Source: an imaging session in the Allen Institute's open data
# Busy cells in motor cortex fall silent as a mouse drinks, then return at their own pace

This mouse was meant to learn to fire one neuron for water. It did not, and earned only 17 rewards in 67 trials. Because rewards came a median of 48 s apart, and once three minutes apart, the session shows something that a run of quick successes would hide: how the surrounding cortex behaves when reward is rare.

The busiest cells fired through cues, deadlines and failures with little regard for any of them. When the spout came within reach and the mouse licked, they stopped almost completely, on all 17 occasions. Some were back in about 11 s. One, which fired in widely spaced bouts, never returned in less than about 23 s. In this small sample of motor cortex, time since the last drink said more about activity than time since the start of the trial.

## The circuit and the task

Layer 2/3 pyramidal neurons of primary motor cortex combine sensory, thalamic and frontal input, excite one another, and drive the deeper neurons that carry motor commands. Here they were imaged about 125 µm below the surface in a year-old, head-fixed male mouse whose excitatory neurons expressed the calcium indicator GCaMP6s. Twenty hand-picked cells gave usable records, at 19 frames per second, through 3.6 minutes of rest and 16.6 minutes of task.

One cell, the conditioned neuron, controlled a motorised water spout. After a sound cue, its fluorescence had 10 s to bring the spout about 6 mm closer, in nine or so steps. A lick then released water. The next trial waited until this cell was quiet, and began with the spout being pulled back. Spout commands followed the cell within about one imaging frame throughout, so the neural and behavioural clocks agree. In published work on this task, mice typically improve within tens of trials, and the conditioned neuron's response roughly doubles by trial 40 (Daie et al., 2026, bioRxiv preprint). How much practice this mouse had is not recorded.

The session had one addition. It ran under a photostimulation protocol, and after each completed trial the rig switched on a blue light for 1 to 5 s. The mouse had received two brain injections more than seven months earlier, so it may have carried a light-sensitive protein, but the records do not say what was injected or where the light was aimed.

Below, "activity" means calcium entry estimated after allowing for the indicator's slow decay, as a percentage of the cell's average during the task. A cell counts as "active" while its fluorescence is more than 50% above baseline. Single spikes may be missed, so silence means an absence of detectable calcium events.

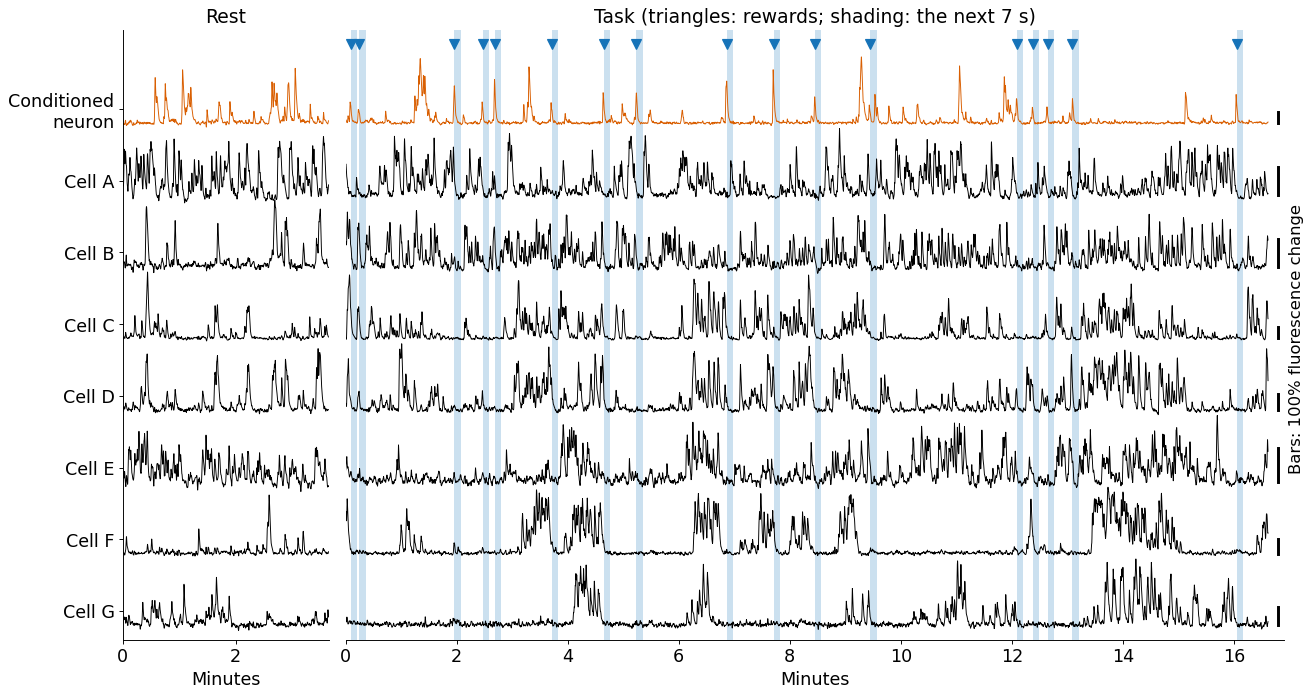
Seven of the conditioned neuron's 19 neighbours, labelled A to G, were active for 18–38% of the task. No other neighbour exceeded about 8%. These seven busy cells produced 83% of the neighbours' activity, and the shaded seconds after each reward cut a gap through all of them.

## Most cells stop at reward

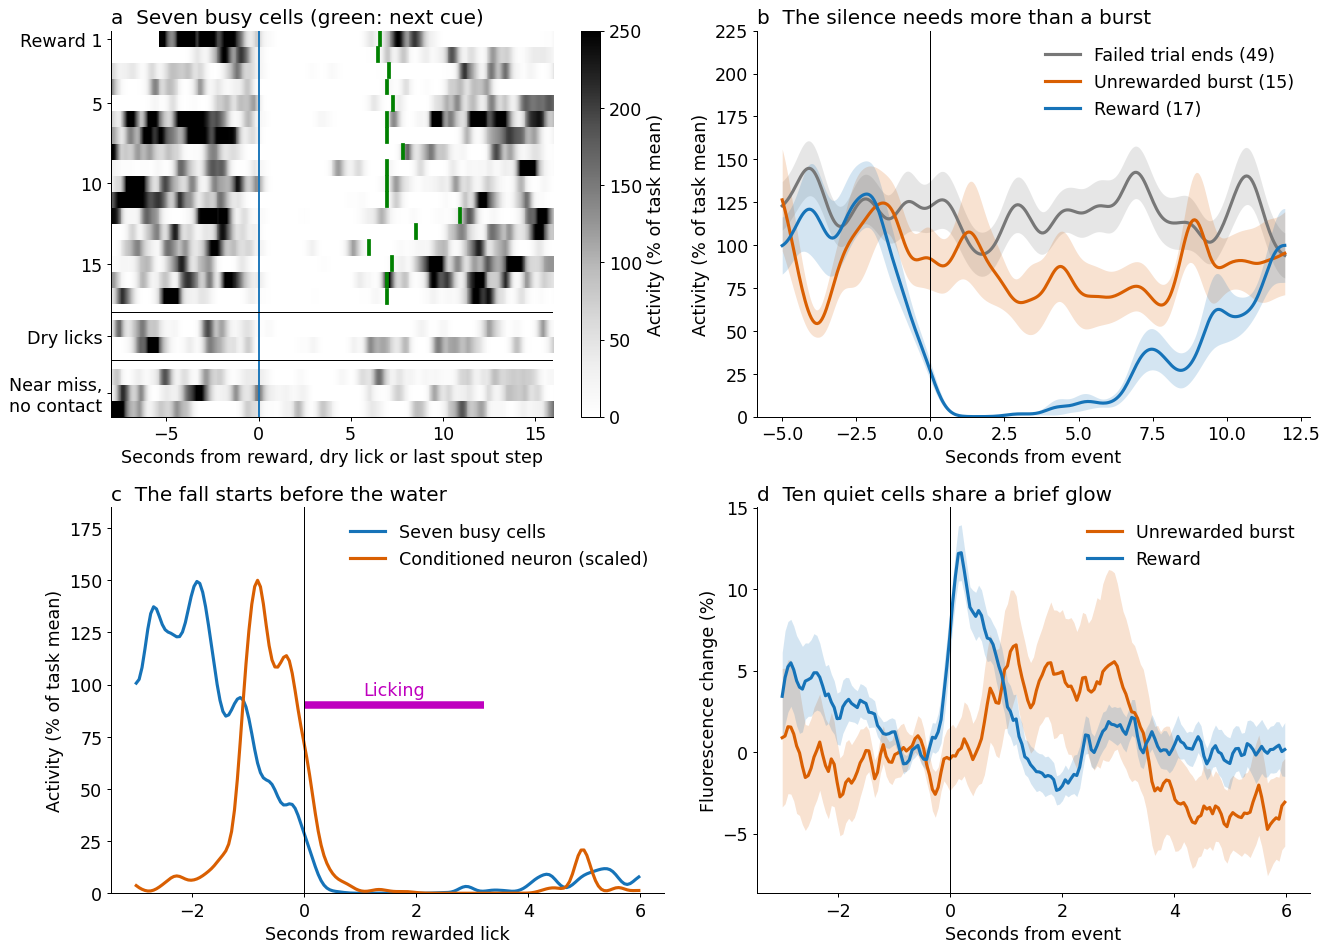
In the seconds before a reward, the seven busy cells ran at 109% of their average. From 1 to 6 s after it they ran at 3% (panel a; p < 0.001 against time-shifted rewards). The first three seconds of that interval were quieter still, at 1%. Even the least complete silence of the 17 reached only 23%. The plain fluorescence tells the same story: these cells were active 29% of the time overall, but less than 1% of the time from 2 to 6 s after reward.

The effect extended beyond the busy cells. The other twelve neighbours together dropped to 20% of their average. Taken singly, 15 of the 19 neighbours fell significantly and none rose significantly, although in the quietest cells some of that fall may belong to the background. The silence also outlasted the drinking. The mouse licked about seven times a second for a median of 3.2 s, while the busy cells stayed nearly silent for about twice as long.

Such uniformity is not the rule in motor cortex. Larger samples in this same task include cells that fire at reward and others that stay active until the next trial (Daie et al., 2026). In the mouth region of premotor cortex, most pyramidal neurons that respond to licking increase their firing and only 15% are suppressed, while fast-spiking interneurons start earlier and fire for longer (Giordano et al., 2023, Journal of Neuroscience). The cells picked here probably serve something other than licking. They could lose their excitatory drive when the mouse turns to drinking, or be held down by inhibition that licking recruits. The recording cannot separate these possibilities.

## The silence starts before the water and can occur without it

The busy cells began to fade while the spout was still approaching (panel c). The conditioned neuron's winning burst started a median of 0.9 s before the rewarded lick. In the last half second before that lick, the busy cells were already down to 42% (p = 0.007). They fell to 13% in the next half second and below 1% in the one after. The mouse was probably already reaching with its tongue, which registered only on contact. It licked a median of 75 ms after the spout arrived, and five times touched it on the way in.

The conditioned neuron's burst was not enough to cause this. It fired 15 other bursts, away from any reward, that earned nothing. At the matching time after those, the busy cells stayed at 80% of average, which was indistinguishable from chance (panel b). After the nine largest they stood at 108%. The end of a failed trial did not silence them either, leaving them at 113%.

Twice the mouse licked a spout that had stopped just short of the goal, and got no water. The busy cells fell from 53% to zero on one occasion and from 90% to 11% on the other. In three more failed trials the spout came seven steps in but was never touched, and the cells dropped to 9–28% (panel a). When it stopped after five or six steps, in seven trials, they stayed at 95%. Only about 3% of five-second stretches away from reward were quieter than 20%. Five near misses are thin evidence, but they agree with the early onset. The likely trigger is the spout's close approach, or the attempt to lick that it prompts, more than the water itself.

The blue light did not start the silence. It came on about 2.3 s after reward, when the cells had already stopped. After failed trials it left their activity unchanged, at 118% before and 111% during (p = 0.5). It did dim the recorded signal by about 4% within a frame or two, too abruptly to be a change in firing.

Brain movement is also an unlikely cause. The tissue shifted in depth around rewards, typically by about 1 µm, but the silence was equally deep whichever depth it settled at. Quiet cells lost only a few per cent of their brightness in the same seconds.

## A faint shared glow marks the first lick

Just as the busy cells stopped, ten of the quietest neighbours brightened together by about 9% (panel d). The glow appeared at 16 of the 17 rewards. It rose at about the moment the tongue touched the spout, peaked about 0.2 s later and was gone in roughly a second, well before licking ended. It also accompanied both dry licking episodes, at a similar size. It was missing at the matching moment of unrewarded bursts, which brought only a later and more variable rise.

A small signal that is shared by every quiet cell probably comes from the neuropil, the mesh of axons and dendrites around the cell bodies. It should not be read as ten reward neurons. One guess is that it shows a volley of incoming activity at the start of licking, which might recruit inhibition that completes the silence. A quick jolt of the brain from the jaw could also produce it, because brain position was measured only every two seconds.

## Each cell returns at its own pace

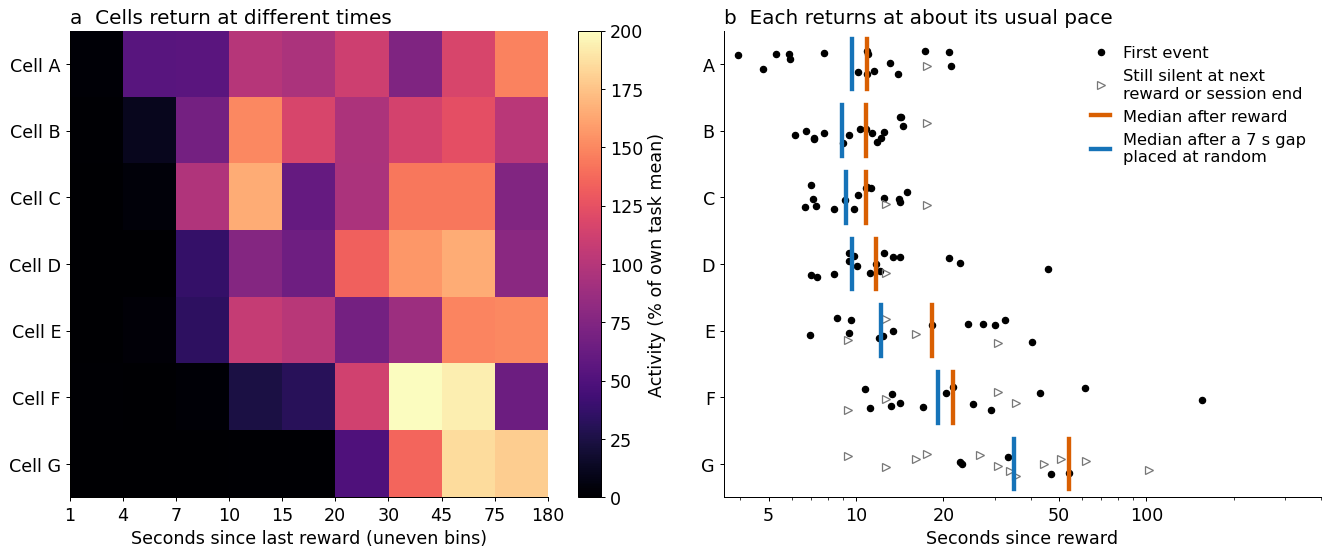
The cells stopped together but restarted separately. Cells A to D produced their first sizeable calcium event a median of 11–12 s after reward, in no fixed order. Cell E took 18 s and cell F 22 s. Cell G took roughly 54 s, an imprecise figure because the next reward usually arrived first. The split between four faster and three slower cells held for both odd-numbered and even-numbered rewards.

Two cells stayed quiet well into the following trial. From 7 to 20 s after reward, cell F ran at 22% of its average and cell G at 1% (both p < 0.001), while cells B and C had fully recovered. Beyond 40 s, cell G reached 176%. It was active in only some of the long waits, however, and had already been silent before 13 of the 17 rewards, so it was a poor guide to how long reward had been absent.

The start of the next trial may help to release the early cells. The spout withdrew and the cue sounded about 7 s after reward, and group activity rose across that moment from 8% to 42% (p = 0.03), most clearly in cell C. After failures the same cue did nothing detectable, with activity at 108% before and 118% after. Because the delay varied little, the cue, the spout's departure and recovery with time cannot be cleanly separated.

Time since reward predicted 22% of the second-to-second variation in group activity in held-out stretches of the session. Most of that was the silence itself: the figure was about 4% with the first 7 s left out, and nothing beyond 20 s. Time since the cue, brain position and time in the session each predicted none.

It is tempting to see a clock in this sequence, but the cells' ordinary habits produce much the same one. If a 7 s gap is placed at random in the task, the next event comes 9–10 s after its start in cells A to D, 12 s in E, 19 s in F and 35 s in G (panel b). No cell was reliably slower than this after a real reward, although E came close (p = 0.06). When cells A to D happened to pause for 7 s without a reward, those pauses also lasted a median of 10–15 s. Reward seems to interrupt firing, after which each cell resumes at about its usual pace, and those that fire in widely spaced bouts take longest.

Signals that build across unrewarded trials are known in projections from orbitofrontal to cingulate cortex (Regalado et al., 2024, eLife), but nothing here requires one. A gradual return of restlessness after drinking would produce the same pattern.

## Between rewards, an ensemble fires in bouts that span trials

Cell F fired in twelve bouts lasting from a few seconds to 97 s, and the longest ran through about six failed trials. Five bouts ended at a reward, six ended without one, and the last was cut off by the end of the recording. Reward was thus one way of ending this state, but not the only way.

Cells C and D tended to join these bouts. The correlation between D and F was 0.60 during the task, compared with 0.08 at rest. It held in every quarter of the task, at 0.48–0.65. It remained 0.58 when the first 20 s after each reward were left out, so the shared silence did not create it. Their frame-to-frame noise was unrelated, as expected of separate cells. Cells C and D were already partners at rest, with a correlation of 0.51 against 0.59 in the task. Cell D's tie to cell B meanwhile loosened, from 0.78 to 0.37. The group appears to have changed members, although the rest period was short and F was seldom active in it.

Activity also shifted between cells. Cell B went from being active 13% of the time at rest to 30% in the task, cell C from 21% to 38%, and cell F from 8% to 30%. Cell A dropped from 44% to 28%, and another neighbour from 26% to 5%.

The most economical explanation is shared input tied to a sustained posture or movement that the mouse adopts while waiting and abandons to drink. Movements that a task does not require are known to modulate neurons across much of the mouse brain (Wang et al., 2025, Nature Neuroscience). No measure of limb movement or arousal was available here, so this explanation remains untested.

## The conditioned neuron stood apart and did not learn

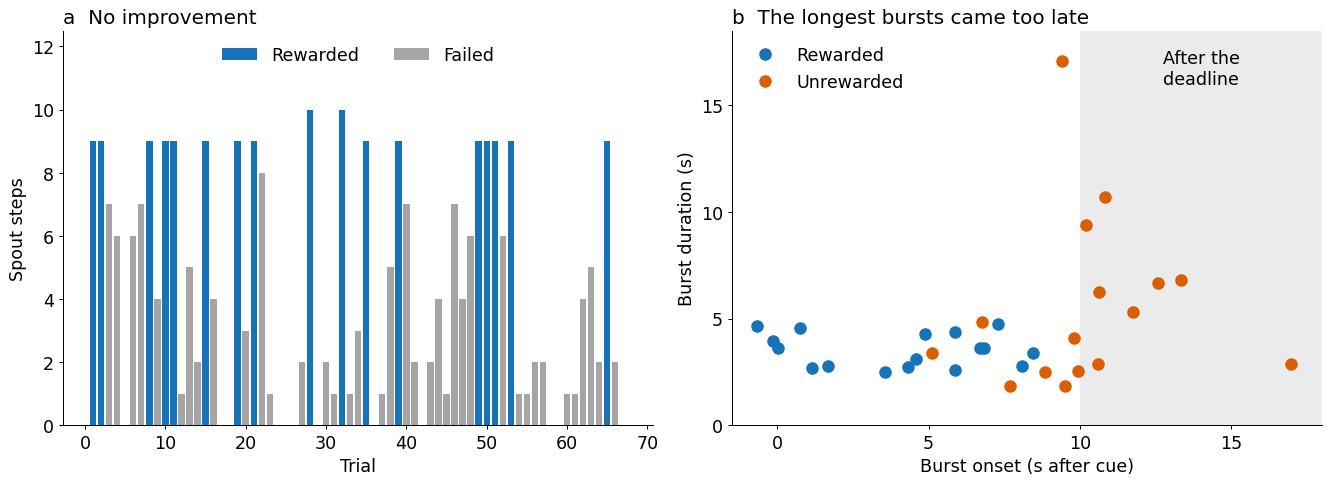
The mouse succeeded on 10 of the first 33 trials and 7 of the last 34 (panel a; p = 0.4). The conditioned neuron's fluorescence during trials showed no upward trend (rank correlation with trial number −0.18). It was active 27% of the time at rest but only 14% during the task. Its large bursts, those that more than doubled its fluorescence, slowed from 3.0 to 2.0 per minute.

Passed through an approximation of the reward rule, its resting activity would have succeeded in about 54% of ten-second windows. Its task activity would have succeeded in 33% of windows placed anywhere, and in 28% of those starting at the real cues, close to the actual 25%. Windows starting at any moment when the cell was quiet, as trials did, also gave 28%. The cue therefore gave no advantage. The comparison with rest needs caution, because a cell chosen for being lively during a short rest will tend to look quieter afterwards.

The mouse had not lost interest in water. It collected every reward within 0.4 s of the spout's arrival, including the last one on trial 65.

The conditioned neuron had no partner among these cells. Its correlations with the 19 neighbours lay between −0.11 and 0.07. In the two seconds before its bursts, no busy cell changed reliably; the best candidate, cell B, rose by about half, which is weak evidence as one of seven tested. It was no more active during the long ensemble bouts than outside them. Published work suggests that learning in this task reroutes preparatory activity towards the neurons that control the conditioned cell (Daie et al., 2026). One guess is that this mouse kept producing a state that did not reach its target, and that 17 rewards were too few to find another. The blue light may also have interfered with learning, since there were no trials without it for comparison.

## Its longest bursts came too late

The conditioned neuron could still fire strongly. Its six longest bursts lasted 6 to 17 s, and all began about 9.5 s or more after the cue, too late to bring the spout in (panel b). The 17 rewarded bursts were all brief, lasting less than 5 s including the indicator's decay, as were 9 of the 16 unrewarded ones.

The simplest reading is that the cell shares its neighbours' fate. A strong burst within the trial brings the spout, the mouse licks, and the cell stops within about half a second. The same burst after the deadline brings nothing and is free to run on, while the next trial waits for it to end. If so, success itself limits how long the rewarded activity lasts.

This reading needs no special drive at the deadline, and bursts showed no reliable tendency to start there. Three of the six long ones did begin within a second of the blue light coming on, so the light may have contributed. The cell did not need it, however, having fired bursts of 11 and 15 s at rest.

## What this session adds

The firm result is that these superficial excitatory neurons stop almost as one when the mouse turns to drink. They begin to stop before water arrives, and they restart over roughly ten seconds to a minute, each at about its usual pace. That result rests on one mouse, 17 rewards and 20 selected cells, so the proportions should not be taken as a census of layer 2/3.

It also suggests a caution about outcome signals in motor cortex. After a success these cells entered the next trial at 8% of their average activity, and after a failure at 108%. Such a difference looks like a memory of the outcome, and downstream neurons could use it as one. Yet it may require nothing more than a spout still within reach, and a circuit, or a body, that is slow to resume what drinking interrupted.

